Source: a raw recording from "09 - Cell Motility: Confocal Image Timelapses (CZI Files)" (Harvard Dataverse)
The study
Live cells with a constitutive red reporter were imaged hourly in hydrogels (3D culture inferred) in four sessions. Species, cell type and gel composition are unstated. The conditions are Control, Stiff and CondMed (inferred: untreated, gel stiffening, conditioned medium), each with three gels and three fields per gel.

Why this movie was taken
It is one field of a motility collection made for cell tracking, not chosen for what it shows. It is CondMed, gel 1, field 2: 10 frames, 1 h apart, labelled hours 15-24; what hour 0 marks and the treatment timing and dose are unknown. Confocal, 10x/0.30; both panels show the same 639 µm field. Left: red reporter in grey, maximum projection of 27 planes (nominal step 5.67 µm). Right: the same signal in red over brightfield (middle plane only), used by the authors to track gel drift. Fluorescence is lightly smoothed, gamma 0.65, with the brightest parts saturated. Drift in xy and focus is uncorrected: shared motion is gel or stage drift, and cells may brighten or fade by moving through the imaged depth. Brightfield also shows objects outside that depth, so lack of red does not mean lack of reporter. Large round outlines are unidentified.

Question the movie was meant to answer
Do individual cells change position or shape over these hours, beyond any drift of the whole field?

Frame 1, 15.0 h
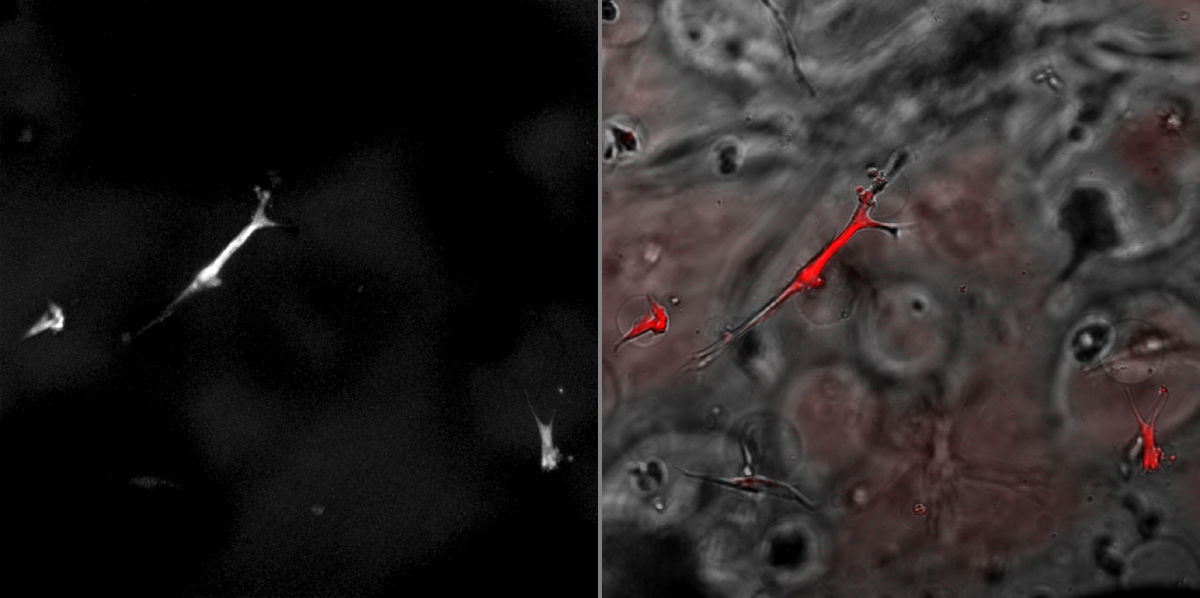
These are living cells embedded in a hydrogel, each making a constitutive red reporter that fills enough of the body and processes to reveal its shape. In other 3D matrices, such cells push out actin-rich protrusions, grip the matrix through integrin adhesions and pull with actomyosin. The body advances only if the matrix yields, is degraded or offers space, and if the rear lets go; otherwise arms can extend and retract while the cell stays put. Conditioned medium presumably adds secreted factors that could shift this balance, though without controls this field cannot show that.

At 15 h several cells are already spread and polarized. The central cell spans some 200-300 µm, with a thick reporter-rich body, a long thin tail and a forked opposite end, suggesting competing protrusions. Rounded, weakly labelled beads cluster at one branch; they could be blebs, shed fragments or debris. A cell near the right edge extends two fine arms from a compact body with similar beads on one flank, and a second, unlabelled body lies out of focus against its other flank. A shorter, wedge-shaped cell lies at the left. At lower left a long two-ended cell carries little reporter, perhaps from low expression or depth. A blurred upright arm rises from its middle into a round outline; being focused differently, it may belong to a second cell. Thin circular outlines beside some cells may mark gel structure that guides them, but that is a guess. One frame gives no direction of travel.

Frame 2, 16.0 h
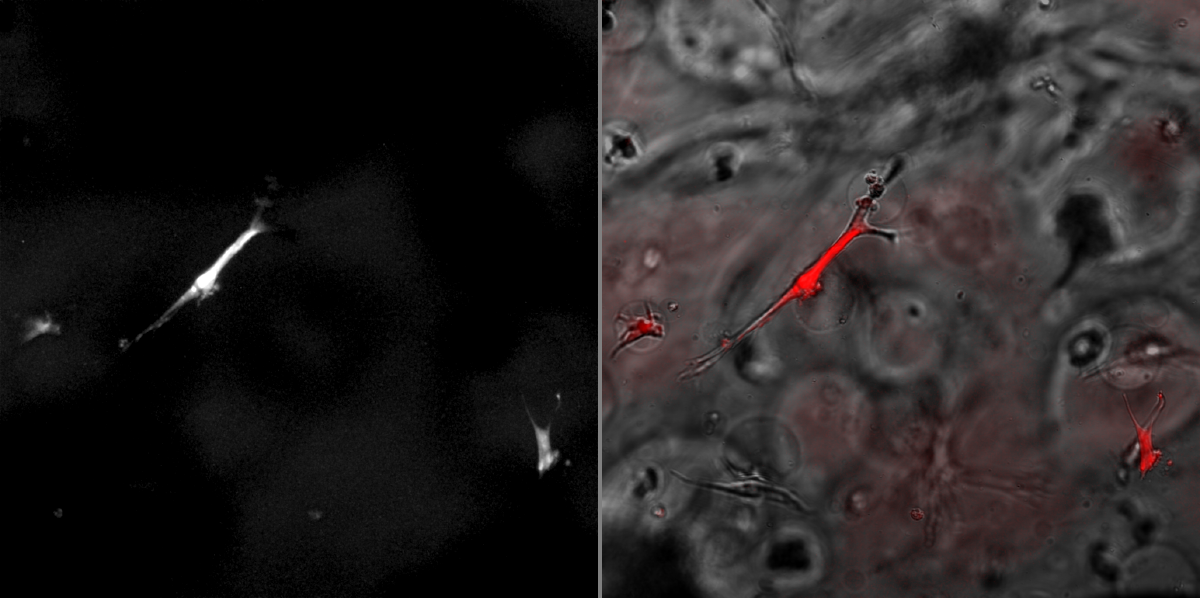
The cells mostly hold their ground this hour and reshape locally. The central cell's body, side branch and fork shift by only about the same few micrometres as the round outlines around them, so that movement is mainly gel or stage drift. Its arms are probably anchored at both ends, with actomyosin tension balanced rather than a rear letting go. Small knobs beside its thick body are more numerous, suggesting local blebs or short protrusions that do not move the cell.

The left cell and the arm in the lower-left round outline change most. The left cell's smooth wedge becomes a ragged body with several short spikes inside its round outline, while its long arm remains; it is probably remodelling its cortex, by actin protrusion or partial retraction. The upright arm at lower left drops nearly flat along the two-ended cell, which itself stays put. Such independent movement makes it more likely that this arm is a second cell, resting on the first and reaching into the round space.

The left cell's reporter signal also drops sharply, but the two-ended cell and the central cell's fork dim too, so a depth shift is likelier than widespread reporter loss, though leakage from the left cell is possible. The right-hand cell keeps both arms.

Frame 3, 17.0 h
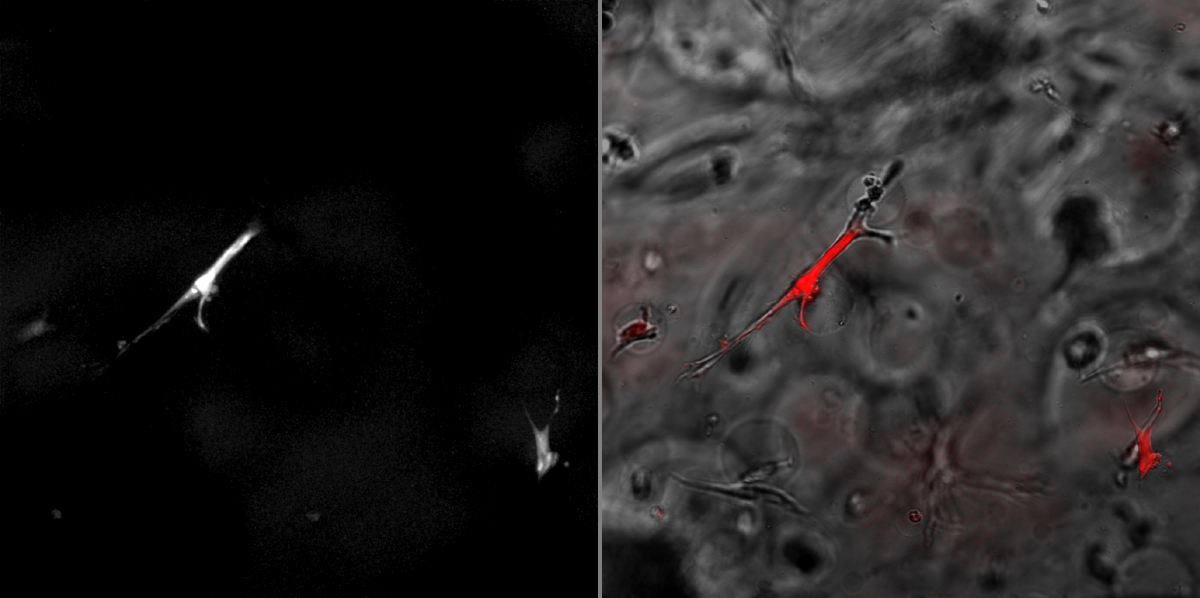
The central cell pushes out a new side arm from its thick middle this hour, at the spot where the knobs had gathered. The curved process reaches roughly 40 µm, so it grew at an average of at least 0.6 µm/min, well within reach of actin-driven extension: membrane ruffles feeding lateral protrusions of fibroblastic cells on suspended fibres advance at about 6.6 µm/min [PMC7374753]. It is filled with reporter, so it is continuous with the cytoplasm, and no matching process is visible there at 16 h. At least one knob was therefore probably an early protrusion rather than a passive bleb. The arm follows the inside of the adjacent round outline, as if that boundary offers an easier path or a surface to grip, though this is a guess.

The body, tail and fork shift only with their surroundings, so the cell is probing sideways without translocating. The older arms presumably still hold it.

The lower-left upper cell swings to the other side of its round outline as a spindle of roughly 60 µm, while the two-ended cell beneath stays still, so the two behave independently. The left cell dims further and pulls in most of its spikes, leaving a compact body with a scalloped edge and one upward arm, probably cortical contraction. The fork's beads also lose signal, which still fits changing depth. The right-hand cell keeps both arms.

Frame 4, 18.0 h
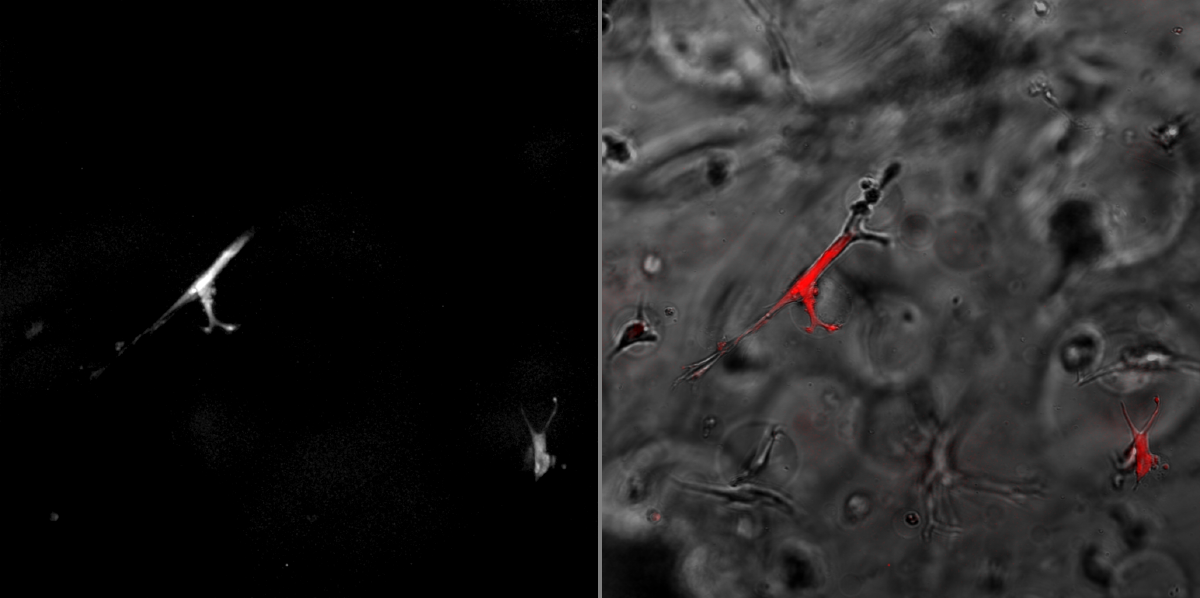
The central cell is turning its exploratory side arm into a sturdier, branched protrusion. The arm has roughly doubled in width, and its tip has split at the far side of the round outline, with the longer branch running almost 30 µm along the inner edge. Surviving and thickening over an hour suggests the tip found adhesion, with cytoplasm and cytoskeleton then filling in behind it. The curved branch strengthens the idea that this boundary guides growth. The main body, tail and older fork still move only with their surroundings, so probing has not become translocation.

The upper cell at lower left now points about 30° steeper and looks longer and thinner, while its base stays put on the two-ended cell. It either pivoted or retracted and regrew between frames; a pivot would suggest the round space is soft or fluid-filled. The left cell becomes a smoother triangle as its scalloped edge disappears, consistent with further partial retraction, and stays dim. The right-hand cell is unchanged: its two arm tips remain about 37-40 µm apart above a stationary body, so this pair of arms looks stably held.

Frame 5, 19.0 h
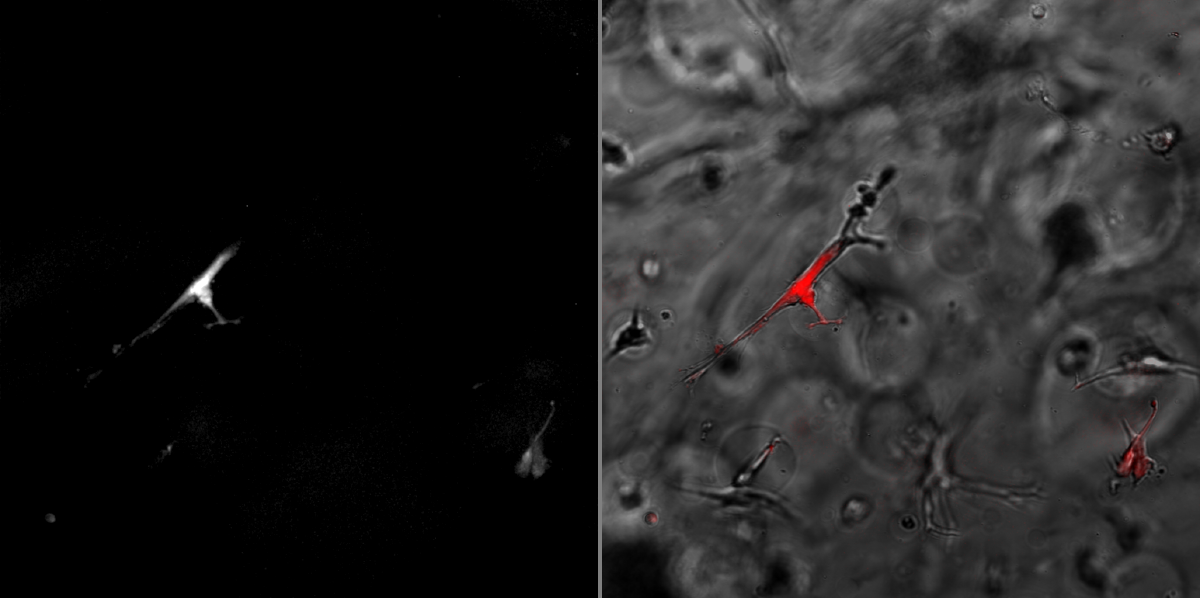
The central cell is drawing its new side arm back in, weakening the earlier idea that the arm was becoming a sturdier, lasting protrusion. The stalk has thinned to a thread while its base swells into a wedge on the body, as if cytoplasm is flowing back. The curved tip is now a straight crossbar, roughly 10 µm off the rim after allowing for drift. That fits actomyosin tension pulling on a tip still held at both ends, after its grip on the boundary failed. The body and fork still mostly follow the field, so the cell probes without relocating.

At the right, reporter now appears in the second body lying against the two-armed cell, while the first body and its beads dim. These are probably two overlapping cells at different depths, with the imaged depth passing from one to the other. One long arm stays labelled and lines up with the second body. The other looks shorter, but it is also going out of focus, so true retraction is uncertain.

The lower-left upper cell swings back to a slightly shallower angle, favouring a pivot. Its tip gains reporter signal as the left cell loses its own, supporting a depth shift over reporter loss.

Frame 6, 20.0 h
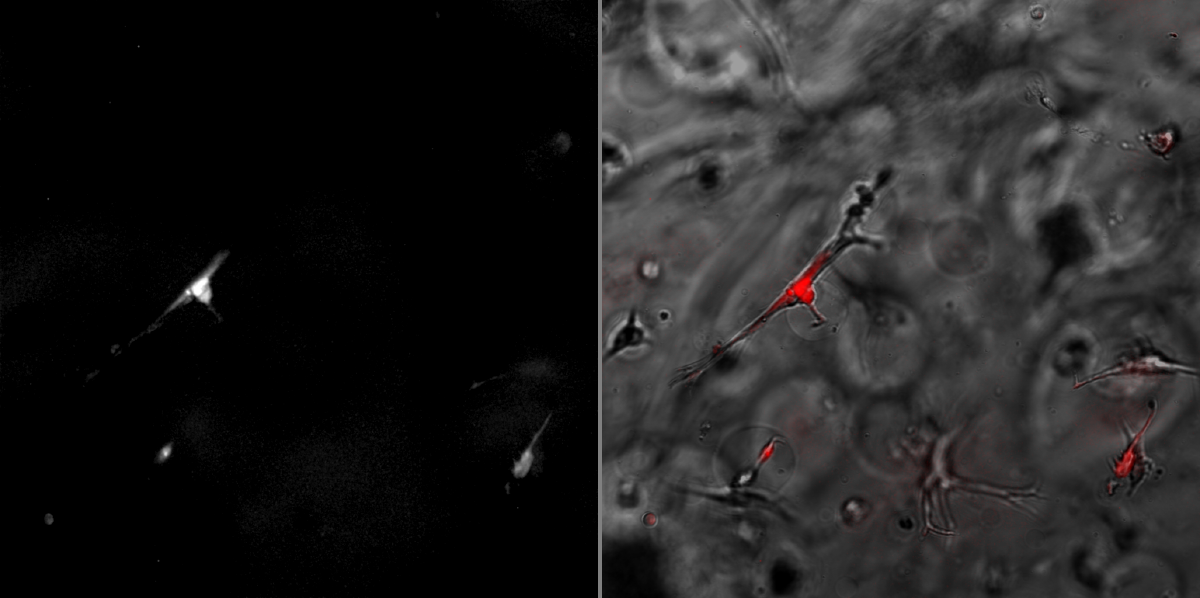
The central cell continues withdrawing its failed side arm. The tip crossbar has shrunk to roughly half its length and lost visible reporter, while the wedge at the arm's base has become rounded lobes. This suggests the tip's last attachments are releasing and the cortex is pulling the base back in. A short stalk remains; the body and fork stay put within drift, so three hours of probing have produced no net movement.

The lower-left upper cell is gathering into two swellings. The outer one is compact and reporter-rich with a thin tip, the other sits at the base on the two-ended cell, and a narrow waist joins them in brightfield. Cytoplasm may be dividing between the two ends of one stretched cell, or two cells may be lying end to end; without a nuclear marker neither can be chosen.

At the right, reporter has passed almost wholly to the second, slimmer body and the long arm that lines up with it, while the first body remains as an unlabelled outline. This again fits two overlapping cells seen at successive depths, with no clear movement. The rounded cell at upper right gains faint reporter as its outline sharpens, favouring a depth shift over new expression.

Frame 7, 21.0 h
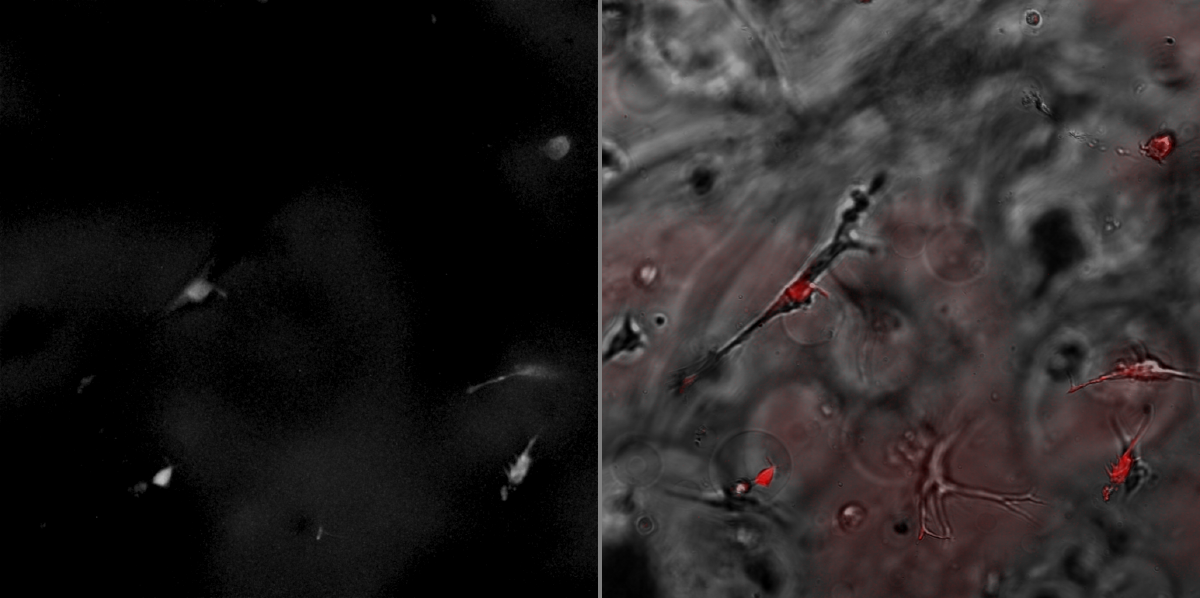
The two swellings of the lower-left upper cell become two compact bodies joined by a short neck. The outer, reporter-rich one moves more than 20 µm relative to the round outline, drawing in toward the base, so the centres close from about 39 to 26 µm; it loses its long tip and becomes a wedge. Actomyosin contraction after the tip let go could explain this. The base rounds up and shows weak reporter. The neck carries little reporter but is distinct in brightfield, so the bodies look physically linked. One cell contracting into two lobes, a late stage of division, or two adhering cells would all fit; no rounded mitotic cell was seen in earlier frames, but hourly images could miss one.

The central cell still makes no net advance, but its side arm is not simply disappearing: the downward stalk has gone and a curved process of roughly 20 µm now follows the outline's upper edge. It has either swung or regrown, so local probing continues. The right-hand pair hold position, and the arm that seemed shortened shows again as a broad defocused outline, so its apparent retraction was at least partly a focus effect.

The central cell's reporter fades in its long arms while several other cells brighten, again pointing to changing depth. Diffuse background is no guide, because it rises in step in other fields of the session, including a control.

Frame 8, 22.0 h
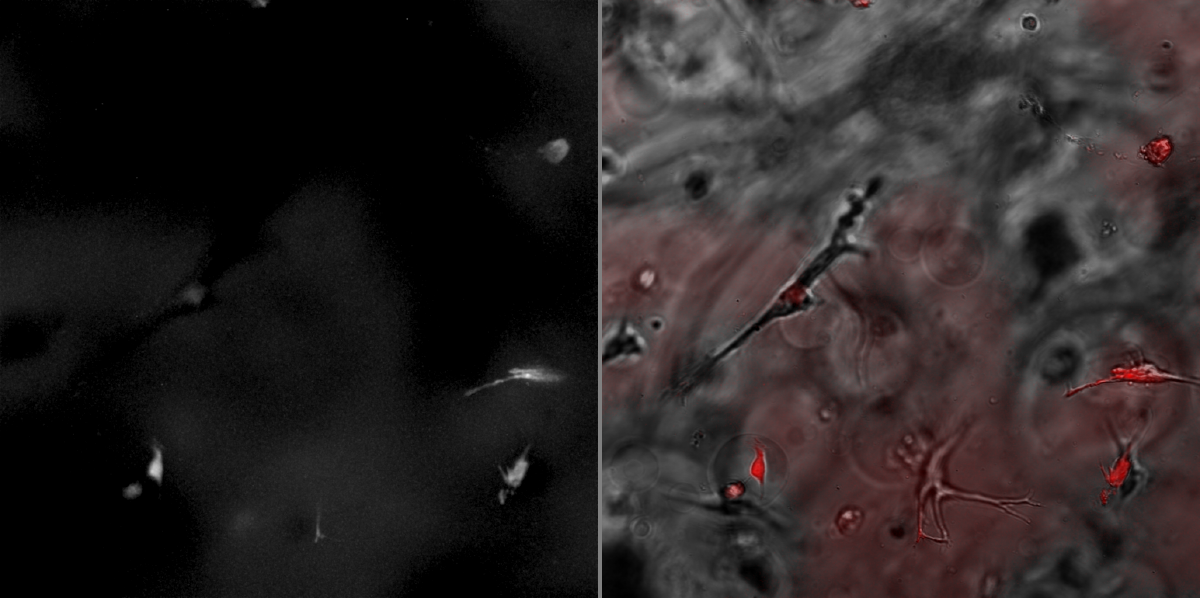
The two lower-left bodies draw apart again, yet a thin thread still joins them. The reporter-rich wedge swings upright, travels about 15 µm beyond drift and lengthens into a spindle of roughly 40 µm tapered at both ends, while the rounded base shifts only with the field and gains reporter. Their centres separate from about 26 to 37 µm, and the short neck of last hour is reduced to a faint strand visible only in brightfield. Shortening last hour and stretching out now looks like contraction and re-extension on a tether, inside a round space that probably offers little resistance. The strand could be a membrane tether between adhering cells, a stretched neck within one cell, or the bridge left by a division. The direction has reversed, so this is not directed migration.

The central cell stays anchored. Its curved process is reduced to a short stub, probably retracted, though its body also loses reporter while the long cell at the right edge gains it, so depth shift may hide part of it. In the right-hand pair, reporter leaves the long arm, but the arm's outline persists out of focus at about its earlier length, so it need not have retracted.

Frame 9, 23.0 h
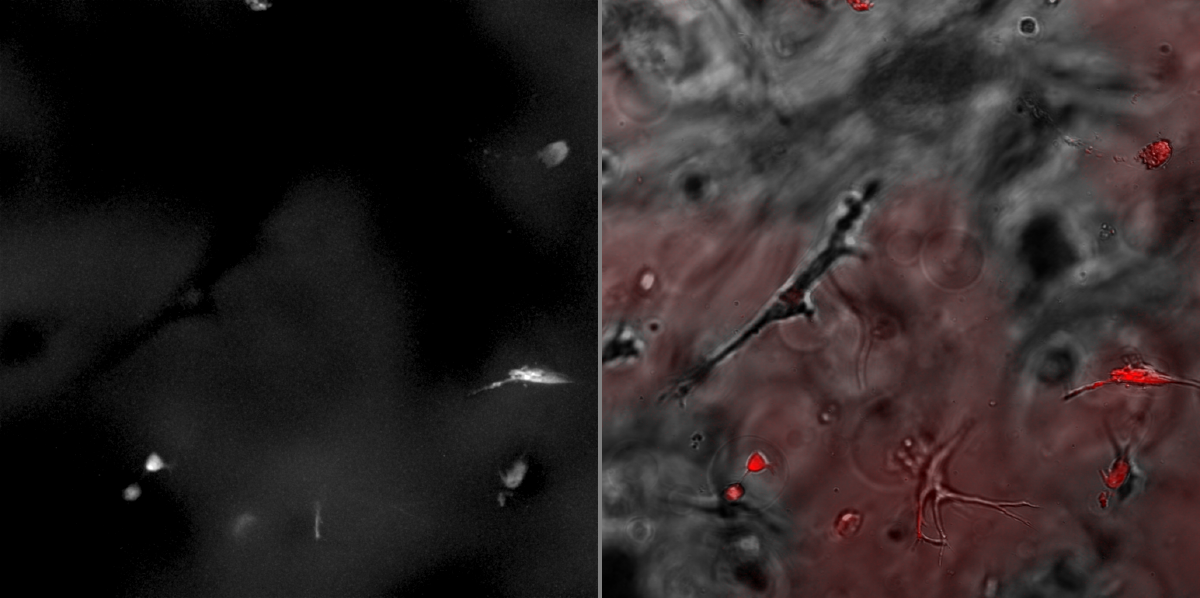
The outer lower-left body contracts again, supporting the idea of contraction and re-extension. Its spindle of about 40 µm collapses into a triangle of roughly 20 µm, and its centre moves only about 5 µm relative to drift. Probably the pointed end lost its grip and actomyosin pulled it in, so this is mostly shape change rather than travel. The rounded base stays put and brightens. One corner of the triangle runs into the thin thread to the base, now clearer in brightfield; the centres are hardly farther apart, about 39 µm against 37, so the link persists and may be what keeps the outer body from wandering off.

In the right-hand pair, the labelled second body is now a smooth oval and reporter no longer fills the long arm. Both arm outlines persist in brightfield but out of focus, so a depth shift explains this better than retraction.

The central cell stays anchored. Its short stub now points down into the round outline, so it has swung or been replaced, while its body dims again.

The rounded cell at upper right stays put within drift but looks knobblier, beside a persistent string of reporter-bearing beads. Blebbing with a fragmented process would fit injury or early death, though focus could exaggerate the texture.

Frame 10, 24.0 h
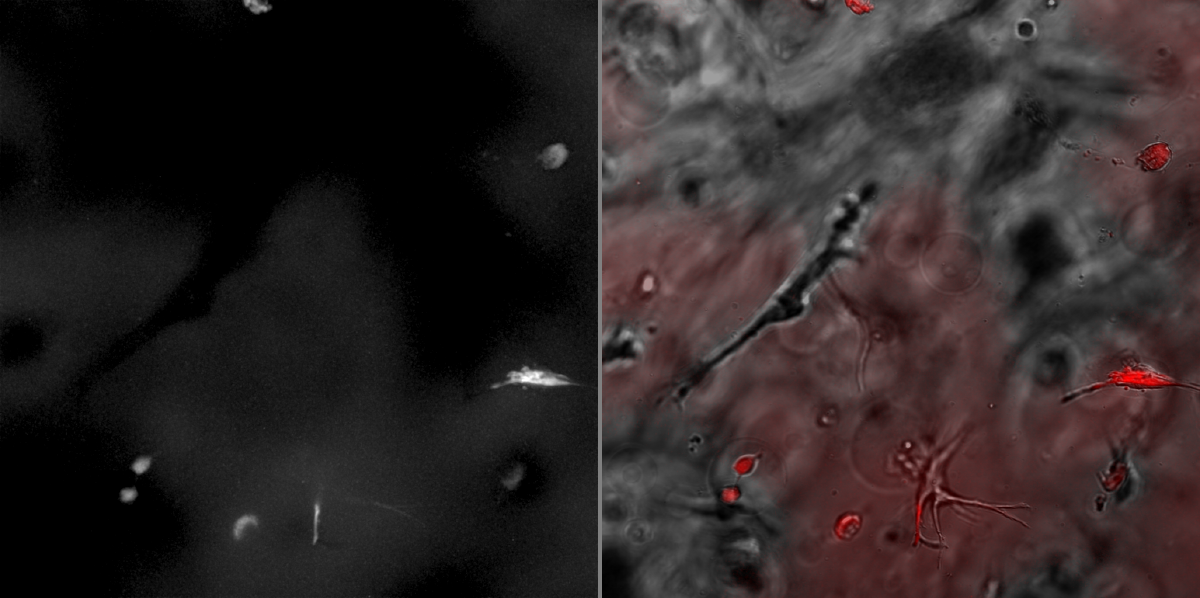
The central cell's side-arm attempt appears to end without net advance. Last hour's stub, about 15 µm long, is no longer visible, and the thick body shows only a smooth bulge. Retraction by cortical actomyosin, of an arm that never kept firm adhesion, is the likely reason. It is not certain, because the body outline is now blurred and has lost its reporter, so a thin remnant at another depth could be missed. The body and tail still move only with the field.

The outer lower-left body shifts about 10 µm beyond drift and changes from a triangle to a compact form tapered at both ends, while the rounded base moves only about 3 µm. A short thread still joins them, in line with one tapered end, and their centres draw slightly closer, from about 39 to 35 µm. The outer body therefore swings about its partner rather than leaving it. Motility here is uneven: one small tethered body moves repeatedly while larger, spread cells remain anchored.

The bottom-centre multi-armed cell shows more reporter along arms already visible in brightfield, and comes into sharper focus as the right-hand pair fades. That favours another depth shift over new growth or reporter loss. One field cannot attribute any of this to conditioned medium.

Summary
These cells sit in a hydrogel, where protrusions can extend and retract without moving the body unless grip, traction and rear release are coordinated. Here the large spread cells mostly probed in place. The central cell grew a side arm at 17 h, at 0.6 µm/min or more, and branched it along a round outline at 18 h. The arm thinned at 19 h, its tip shrank at 20 h, and a short process re-formed at 21 h. It was probably retracted by 24 h, although simultaneous dimming and defocus leave that uncertain. The left cell grew spiky at 16 h, then compacted from 17 h. At the right, two overlapping cells came into the imaged depth in turn; their arms kept nearly constant outlines, so no real lengthening or shortening is established.

At lower left, a small cell resting on a two-ended cell swung across a round space from 16 to 20 h, then drew into two compact bodies by 21 h. A neck, later a thin thread, still joined them at 24 h. Actomyosin tension and adhesion failure are plausible causes but were not imaged. Early cells faded to dark silhouettes as they blurred, while cells coming into focus gained signal. The same exchange occurs in another field of this gel, but not in a control field with steady focus, so it mostly reflects depth shift. The diffuse background fell to 19 h and rose after 20 h in all four fields compared, including a control, so it says nothing about these cells.

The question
Partly. Shape change is clear: the central cell's new arm at 17-19 h and the lower-left cell's swings at 16-18 h cannot be whole-field drift. Position change is weaker. The outer lower-left body moved about 20 µm toward its partner at 21 h and about 15 µm back at 22 h, but from 20 to 24 h it ended only about 12-16 µm from its start, still tethered, so it mostly oscillated. The central cell ended within about 5 µm of its place relative to a neighbouring round object. Landmarks drifted tens of micrometres, by unequal amounts, so slow migration of 10-15 µm could be missed or mimicked elsewhere. Conditioned medium's effect cannot be judged.

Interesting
1. The central cell's side arm followed a round outline at 17-18 h and again at 21 h. The boundary may offer adhesion or an easier path. Confidence is moderate for the association, low for guidance. Test by labelling the gel and adhesions, and comparing arm directions with randomly placed outlines.

2. The lower-left cell went from one elongated form at 17-19 h to two compact bodies joined by a neck at 21 h and a thread at 22-24 h. This could be late division, one cell pinching into two lobes, or two cells held by a tether; no mitotic rounding was seen at hourly sampling. Confidence is high for the link, low for its nature. Test with membrane, nuclear and midbody labels, a deeper stack and 5-minute intervals.

3. The rounded upper-right cell kept a long string of beads nearby at 20-24 h. It could be a fragmenting process of an injured cell, or residue left on withdrawal. Confidence is low, since their connection is unproven and the cell was out of focus early on. Test with a viability dye, a caspase reporter and membrane label, starting before the cell rounds.

